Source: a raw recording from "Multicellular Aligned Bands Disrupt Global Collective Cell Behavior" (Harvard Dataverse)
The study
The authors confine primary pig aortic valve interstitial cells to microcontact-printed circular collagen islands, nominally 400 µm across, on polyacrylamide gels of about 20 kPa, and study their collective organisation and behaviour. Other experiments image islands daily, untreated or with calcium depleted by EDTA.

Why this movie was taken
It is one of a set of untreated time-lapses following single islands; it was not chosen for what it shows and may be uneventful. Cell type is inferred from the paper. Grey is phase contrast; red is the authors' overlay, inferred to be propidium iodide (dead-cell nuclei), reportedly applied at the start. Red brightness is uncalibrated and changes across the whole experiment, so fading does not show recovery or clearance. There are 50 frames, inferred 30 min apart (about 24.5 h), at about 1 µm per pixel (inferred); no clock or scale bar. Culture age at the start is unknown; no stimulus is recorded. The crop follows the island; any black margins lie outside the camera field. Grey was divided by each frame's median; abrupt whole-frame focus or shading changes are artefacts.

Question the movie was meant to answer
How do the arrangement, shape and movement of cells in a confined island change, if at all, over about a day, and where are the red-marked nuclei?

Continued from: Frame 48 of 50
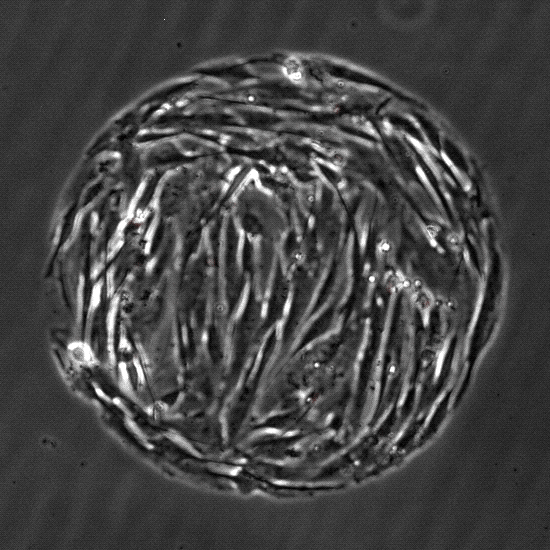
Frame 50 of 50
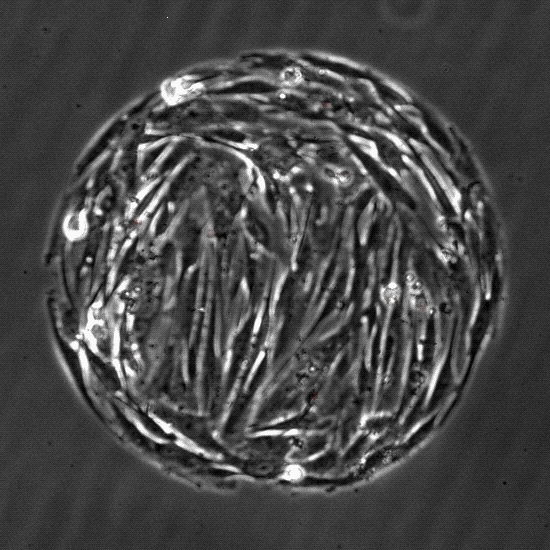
Cells are still rounding and respreading at the rim as the movie ends. At the lower left, what is probably the same rounded cell shifts inward and becomes a teardrop tapered along its neighbours, then opens within 30 minutes into a ragged, branched mass. That fits mitosis or reversible retraction, with no clear pair. A ring on the upper-left rim turns lobed, and a horseshoe-shaped cell appears at the left rim. A granular mass on the lower rim does the reverse of respreading, compacting into a bright ball, so mitosis, detachment or injury is possible.

Beneath the arch, the bent strand splits into two arms, then gives way to a curved band linking arch and interior, probably daughters and neighbours realigning. A faintly propidium iodide-marked body below moves a fifteenth of the island's diameter toward the arch while another stays put, again suggesting local carriage.

Over the day, the arch and steep streams persist despite constant turnover of cell shape. Marked nuclei remain scattered; fading prevents a final death count.

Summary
Valve interstitial cells adhere only to the printed collagen, so cells at the boundary lie along it while interior cells pack into local streams. From the start, an upper arch lay over oblique or steep interior streams. Breaks in the rim closed or narrowed as cells spread (upper rim by 3.5 h, upper left by 7 h), and the outline became smoother by the end, despite passing inward notches.

Within this layout, cells repeatedly rounded and respread, usually within 30–60 minutes. Many were dividing: clear pairs appeared from the first hours, with clusters around 8–9 h and 10–10.5 h and more until about 23 h. Retraction fibres probably helped daughters reuse their mother's footprint, as shown in other cells (PMC7614879). Other roundings may have been reversible retractions.

The interior spindles became more parallel: their overall alignment (0 none, 1 perfect) rose from about 0.3 in the first hours to 0.5 at the end. Much of the rise came early and none at the abrupt refocusing at 12.5 h, so focus does not explain it. Three other untreated islands also ended more aligned than they began. The island neither rotated as one nor tore apart. Scattered dead nuclei stayed or were carried locally, probably by living neighbours. Division probably added cells, but losses were not counted.

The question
The movie answers this partly. The overall plan is stable: the rim-aligned arch and steep interior streams are recognisable in frames 1, 19, 27, 38 and 50. Within it, the interior gradually reorients, so local directions at the end match those at the start only partly. Individual shapes change constantly through rounding, division and respreading (frames 17–19, 25–27, 35, 40–43). Movement is local and unsynchronised, including opposite motions of neighbouring bodies (frame 43).

About 13 propidium iodide-marked nuclei lie scattered through rim and interior in frame 1, with no clustering at the centre. Twelve remain traceable to frame 19; the signal is lost around frame 21. The other islands lose it at about the same time and regain it later, so this belongs to the imaging. When eight faint marks return in frame 26, seven lie within about 25 µm of a body marked before, and nine are detectable in frame 50. Many dead bodies therefore probably stayed attached all day; new deaths, clearance and a final count cannot be given.

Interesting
1. Several mothers split along their stream and daughters respread within it (frames 17, 25, 35), so division might maintain alignment. Confidence is moderate: one lower-rim division lay across the rim (frame 21) and another was tilted (frame 22). Imaging labelled chromatin and membrane every few minutes would give division angles; blocking division would test whether order depends on it.

2. Dead bodies remain attached and travel in opposite directions along adjacent streams (frame 43). One covers about 90 µm of the lower rim in 3.5 h, and probably the same one later rides up the right-hand stream. Living cells may slide past each other and drag them; the motion is clear, the mechanism uncertain. Tracking labelled living nuclei beside persistently labelled dead ones would test it, and junction staining would show whether dead cells are still gripped.

3. The arch meets the steep streams at a comet-shaped orientation defect below its apex, present throughout though it wanders. A similar one lies toward the lower left in most frames from about frame 9, while the extra mismatch at the right shoulder is no longer detected after about frame 38. Two such defects are what boundary-guided spindle cells form in small discs (PMC8767198). Whether they concentrate stress here is speculative. Orientation mapping with traction microscopy across many islands, and islands of other shapes, would test it.

